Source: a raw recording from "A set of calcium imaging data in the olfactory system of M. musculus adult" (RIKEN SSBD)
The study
Living adult mice are imaged by two-photon microscopy at several stages of the olfactory system, to compare activity during nasal airflow and during odors at several dilutions.

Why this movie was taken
It is one trial of a series that also includes increased-airflow trials. The odor is amyl acetate 1:2000 (read from the file label), with artificial sniffing, one cycle per 0.6 s (inferred). The strip is in olfactory bulb glomeruli; the signal is thought to come from mitral/tufted cell dendrites (inferred). The indicator is GCaMP, variant not recorded, brighter when calcium rises. Both panels show the same 509 x 24 µm strip, 0.66 µm per pixel, enlarged 3x. Top: fluorescence in gray, lightly smoothed. Bottom: dF/F against the mean of 36-41 s, with 4 µm blur: black no change, red +30%, yellow +80%, white +150% or more, blue -25%, cyan -50%. There are 264 frames, 0.106 s apart, each the mean of 3 scans, covering 36.0 to 63.9 s of a 69 s recording. No stimulus or breathing trace exists; onset near 43 s is only inferred from sampled trials of the series. Motion and bleaching are not corrected. The recording was not chosen for its content and may be uneventful.

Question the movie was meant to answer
Does glomerular calcium change during the odor trial, where along the strip, when, and with any relation to the sniff cycle?

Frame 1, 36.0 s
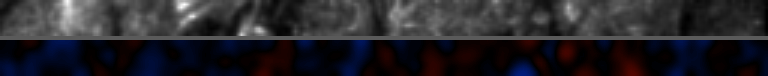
The strip probably crosses several glomeruli of the olfactory bulb, the neuropil balls where axons of olfactory sensory neurons expressing the same receptor converge on the apical tufts of mitral and tufted cells. In the mouse each is typically 50-100 µm wide, so this 509 µm line could sample perhaps five or six receptor channels. Odor binding makes the sensory axons release glutamate, the tufts depolarize, and calcium enters through voltage-gated channels and NMDA receptors; periglomerular and short-axon cells shape that drive by inhibition. Nasal airflow itself can also excite some sensory neurons mechanically, so artificial sniffing may pace the tufts even without odor. The trial asks which glomeruli amyl acetate recruits or suppresses, and whether calcium follows the 0.6 s cycle.

For now the tufts appear to be at rest. GCaMP fills finely textured neuropil, interrupted by darker gaps that may be glomerular borders or vessels, and a few brighter processes, whose brightness could reflect more indicator or higher resting calcium. Departures from baseline are weak, of both signs and scattered in patches mostly smaller than a glomerulus, as expected from noise, slight tissue movement or minor spontaneous activity. One frame cannot reveal sniff coupling.

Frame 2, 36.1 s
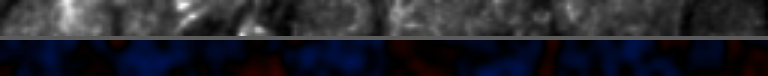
The tufts still appear to be at rest, with no glomerulus showing a rise that stands out from baseline flicker. The weak patches have rearranged within a tenth of a second: several that were slightly above baseline are now at or below it, while the bright processes and darker gaps have stayed in place. GCaMP usually takes a few tenths of a second or more to dim after calcium falls, so such quick reversals are more likely noise or slight tissue movement than calcium being cleared from dendrites.

More of the strip now sits a little below its mean. If shared by many glomeruli, such a dip could be a trough between sniffs, since airflow drives many receptor channels together, but a small shift in focus would look the same. This interval spans only about a sixth of a sniff cycle; a sniff-paced signal would have to return about every 0.6 s.

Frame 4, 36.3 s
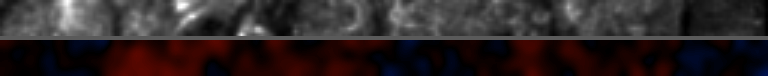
Calcium is probably rising in the tufts of some glomeruli, most clearly in the compartment just before the bright curved processes. Its GCaMP signal goes from below its mean to faintly above it, then to roughly a tenth above across about 65 µm, the width of a typical glomerulus. A weaker rise runs through the bright processes and the neuropil beyond them and reappears in parts of the farther half, while the dim compartment at the far end dips slightly and the first compartment stays near baseline.

Unlike the earlier scattered flicker, this change builds over two steps and partly follows tissue compartments. That makes the preceding dip more plausible as a trough between sniffs. Because odor is not expected until about 43 s, airflow-driven sensory input is a reasonable guess; spontaneous bursting or a small focus shift could also explain it. Sniff pacing would require the same glomeruli to peak again about 0.6 s later.

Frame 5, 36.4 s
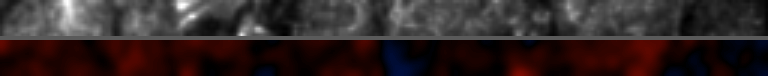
Calcium is probably rising weakly in more of the tufts, so the change no longer centres on one glomerulus. The first compartment, near baseline a tenth of a second ago, is now about 4% above it, and the compartment before the dark border climbs to roughly a tenth above its mean at its far side, fading at the border. The dim end shows only weak, mixed changes, while a patch just past the middle gap dips slightly below baseline.

The compartment before the bright processes keeps most of its rise, about 7% now against 8% one step earlier, so it is near its crest rather than collapsing. A rise shared by several receptor channels but peaking at slightly different moments fits airflow-driven input better than independent bursts; mitral and tufted cells prefer different sniff phases in other recordings (PMC7378796). The branched processes past the middle gap do not join in, which argues against a brightness change of the whole field. A small focus shift could still contribute.

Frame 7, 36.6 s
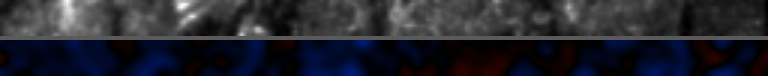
The weak rise shared by several glomeruli has ended, and most tufts now read slightly below their mean. The first compartment and the one before the bright processes fell to around baseline within a tenth of a second and sit about 3% low, while the far part of the compartment before the dark border stayed raised one step longer and then dropped below its mean. The branched processes and neuropil just past the middle gap changed little throughout, and the dim far end is mixed.

This dip comes about 0.5 s after the earlier one, roughly a sniff cycle apart, so a trough in airflow-driven input is a good candidate, with glomeruli differing slightly in phase. The swing is only a few percent and is not too fast for GCaMP: in other mice GCaMP6f follows mitral/tufted calcium from one sniff to the next (PMC7378796). One return is not yet a rhythm, and noise or slight tissue movement could contribute. No odor-like, sustained response has appeared.

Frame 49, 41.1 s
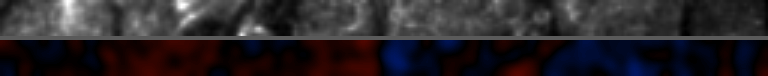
The tufts remain in their pre-odor state, with no sustained rise or fall, but several glomeruli are being paced by the artificial sniff. Over about seven cycles since the last note, and already in the first ones, calcium swings every 0.60 s. The swing is about ±6% in the compartment before the curved processes, ±4% in the one between those processes and the middle gap and in the one before the far border, and ±2-3% in the first compartment. The branched processes and neighbouring neuropil just past the gap show no detectable rhythm (under 1%).

That selectivity is what airflow-driven sensory input to only some receptor channels would give; sensory neurons in the nose respond to pressure as well as odor (PMC8007577). Whole-field brightness changes cannot skip one glomerulus, and the tissue slides sideways by only about 0.01 µm at this rhythm, far too little to produce the swing. Slight in-and-out focus movement cannot be fully excluded. The compartment before the far border peaks about 60 ms after the earlier ones, so glomeruli differ a little in sniff phase.

That compartment also flared once to about +11% near 38.2 s and reads slightly low over the latest cycle.

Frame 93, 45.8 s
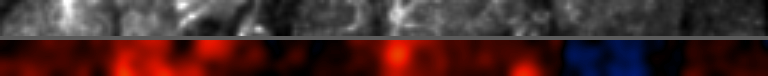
Odor has probably reached the nose, and the tufts of several glomeruli are strongly excited, in a staggered order. The first compartment fires first, from about 42.8 s, followed within a tenth of a second by the compartment between the curved processes and the middle gap and by the branched processes beyond it. The first compartment then rises in separate sniff-paced surges at about 42.9, 43.5 and 44.1 s, reaching 35% above baseline. The branched processes climb more smoothly to a compartment mean of about 44%, with local peaks near 80%; the small structure farther along, possibly one dendritic branch or a juxtaglomerular cell, peaks locally about as high.

The compartment before the curved processes joins only at about 43.4 s, one sniff later, and builds to about 30% at 45.2 s, when the first compartment has already fallen to 5-15%. A less sensitive receptor or early local inhibition could delay it.

The compartment before the far border is not recruited. It reads about 3% low over the last cycle, and it was similarly low shortly before odor, so inhibition by periglomerular or short-axon cells is only one possibility.

The 0.6 s rhythm now rides on the raised calcium, peaking near 45.2-45.4 s in several compartments.

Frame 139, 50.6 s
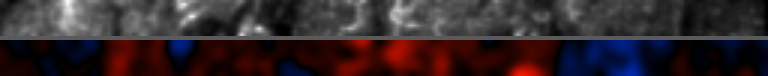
The odor-related excitation is fading at different rates in different glomeruli. Tufts in the compartment before the curved processes decline from roughly 25% above baseline to 10% or less, and the first compartment falls from sniff-paced surges of about 16% to around its mean. The branched processes past the middle gap settle near 13% instead of returning to rest, and the small structure farther along stays raised at about 15-20%. Such unequal decay could reflect sensory neuron adaptation, GABAergic feedback onto axon terminals and tufts, or a drop in odor; without a stimulus trace these cannot be separated.

The compartment before the far border now sits steadily about 5% below baseline, and its sniff-paced swing is about half its size before odor. Airflow-driven excitation of this glomerulus may therefore be reduced, by lateral or presynaptic inhibition or by weaker sensory input. One spot on the curved processes also sinks to about 10% below baseline beside raised tissue; a selectively suppressed process or slow focus drift could explain it.

The 0.6 s rhythm continues in most compartments, for example a shared rise at 50.1-50.2 s, dip at 50.4-50.5 s and partial recovery by 50.6 s. The branched processes, which ignored the sniff before odor, now follow it by about ±3%, so odor carried on each sniff probably drives them.

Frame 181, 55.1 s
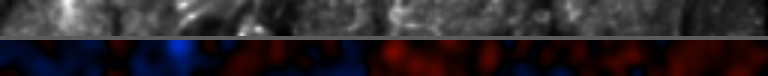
Odor-driven excitation has held a low plateau for several seconds and is now ending in most places together. From about 51 to 54.5 s the branched processes past the middle gap stayed about 10% above baseline, locally more, the small structure about 15%, and the compartment before the curved processes only 3-5%, all still pulsing with the sniff. From about 54.6 s they drop: the small structure is back at baseline by 55.0 s, the compartment before the curved processes sits around or just below it, and the branched processes are down to about 7% and falling. A common end about 12 s after onset suggests that odor was withdrawn, rather than each glomerulus adapting separately.

The compartment before the far border moves the opposite way. It was about 5% low for most of the plateau, easing briefly near 52 s, then returns to baseline by 54.9 s and sits slightly above it at 55.0-55.1 s, as the excited glomeruli let go. Shared movement is a poor explanation for such opposite changes; release from inhibition, or restored airflow-driven input, fits better.

The spot on the curved processes stays 10-16% low and does not recover with the others, so focus drift may contribute there.

Earlier compartments dip at 54.6 s, recover by 54.9 s and dip again at 55.1 s, keeping the 0.6 s sniff rhythm.

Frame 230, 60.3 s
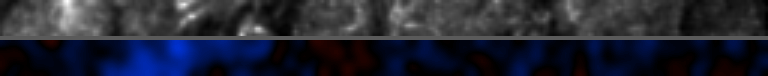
The last raised glomerular region has lost its excitation, and the compartment before the curved processes, recruited a sniff late but for several seconds, has gone into an undershoot. The branched processes fell to baseline by about 55.5 s and now sit about 3-6% low. Tufts in the compartment before the curved processes pass below baseline from about 55.7 s, reach about 15% low by 58 s and stay there across nearly 60 µm, extending onto the curved processes, where the deficit is about 20%.

The deficit grows over two to three seconds after the other glomeruli let go and spares the branched processes, which had responded more strongly, so it is not a simple aftermath of excitation. This glomerulus had the largest sniff-paced swing before odor, and that swing is now less than half its former size. Reduced airflow-driven sensory input or lasting GABAergic inhibition would lower both resting and sniff-paced calcium. In a companion trial with increased airflow instead of odor, the same compartment also undershot, from about 56 s, which argues against an accident of drift in this trial; focus change is still possible, especially at the curved processes.

The compartment before the far border recovered fully, averaging about 1% above baseline until about 58.7 s with its sniff swing restored, then slipped to about 3% low.

Several compartments dip together at 60.0-60.2 s and partly recover by 60.3 s, continuing the 0.6 s rhythm.

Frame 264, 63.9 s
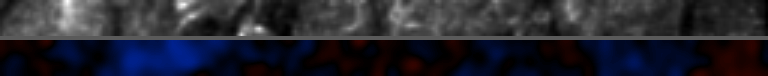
The glomerular tufts have mostly returned toward baseline, while the compartment before the curved processes recovers only slightly. Its calcium still swings between about 9 and 19% low, averaging about 13% now against 15% at the previous note, more than 8 s after its undershoot began. That is long for a simple post-burst potassium current, so reduced sensory input, prolonged inhibition or focus drift is likelier.

The compartment between the curved processes and the middle gap is being driven by the sniff. Its latest pulse is raised at 63.3 s, peaks near +10% at 63.4 s across roughly 50 µm with sharp borders, and is near baseline by 63.6 s. It is one of a series: pulses of 3-10% came at about 60.4, 60.9, 61.6, 62.2, 62.7 and 63.4 s, one per 0.6 s cycle, and as large on average as before odor. The branched processes just across the gap again show almost no rhythm. Input paced by airflow therefore persists in this glomerulus after odor, and movement of the whole field cannot account for a pulse that stops at a glomerular border.

The compartment before the far border keeps a similar swing, peaking slightly later in the cycle, around a mean about 3% low. The far end is slightly raised, so uniform bleaching cannot explain the remaining deficits.

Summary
In olfactory bulb glomeruli, sensory axons sharing a receptor excite mitral/tufted dendrites, local interneurons restrain them, and GCaMP reports the resulting calcium. Before odor, several glomeruli already pulsed every 0.60 s, by up to ±6%, while the branched processes past the middle gap stayed still.

From about 42.8 s, odor probably recruited glomeruli in a staggered order. The first compartment led with sniff-paced surges to 35% and faded within about 4 s. The branched processes reached about 44% (locally near 80%) and held about 10% until 54.5 s. The compartment before the curved processes joined one sniff later, at about 43.4 s, peaked near 30% at 45.2 s and had fallen to 3-5% by 51 s. The compartment before the far border was not excited; it stayed about 5% low from about 46 s.

Excitation ended together near 55 s, about 12 s after onset, and the compartment before the far border then returned to baseline. From about 55.7 s the compartment before the curved processes sank to about 15% low and stayed low to the end.

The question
Answered for where and when, largely for the sniff. Calcium changes during the trial, glomerulus by glomerulus, from about 42.8 to 55 s. Odor remains an inference without a stimulus trace. The companion trial with increased airflow gives a different pattern: the compartment before the far border, low here, rises there to about 80%, and the branched processes rise only briefly. This supports odor-specific recruitment, but it is a single trial and not a blank.

Sniff coupling is well supported. A 0.60 s rhythm is present before, during and after odor, stops at glomerular borders, and peaks about 60 ms later in the compartment before the far border than in the earlier ones. The branched processes follow the sniff only during odor. Sideways tissue movement at that rhythm is only 0.01-0.03 µm, too small to explain it. Without an airflow trace, the exact phase relative to inhalation is unknown, and slight focus movement is not fully excluded.

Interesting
1. Airflow and odor seem to use partly separate glomeruli. The compartments that pulse without odor include the strongest responders to increased airflow, while the branched processes ignore the sniff until odor arrives. Mechanical sensitivity of sensory neurons, or a trace odor in the air, could drive the first group. Confidence is high in the selectivity, low on cause. Test with odor-free filtered air, graded airflow and imaging of sensory axon terminals.

2. The compartment before the far border falls about 5% during odor, halves its sniff-paced swing, and recovers as excitation ends. Lateral or presynaptic inhibition could do this, but in other recordings suppressed mitral/tufted calcium nearly always came with less glutamate input (PMC8059884), so weaker excitation is a strong rival. It also dipped before odor, so confidence is moderate in the fall, low on cause. Test with repeated trials, glutamate imaging and silencing of short-axon cells.

3. The undershoot before the curved processes lasts over 8 s, with a smaller sniff-paced swing, and recurs after increased airflow. Adapted sensory axons or lasting inhibition could lower the airflow drive; after 30 s of odor, glomerular responses stay reduced for minutes through sensory neuron adaptation (PMC4585128). Focus drift is a weaker rival for the compartment, but a strong one for the curved processes. Confidence is moderate that calcium falls. Test with a calcium-independent red marker and GABA receptor blockers.

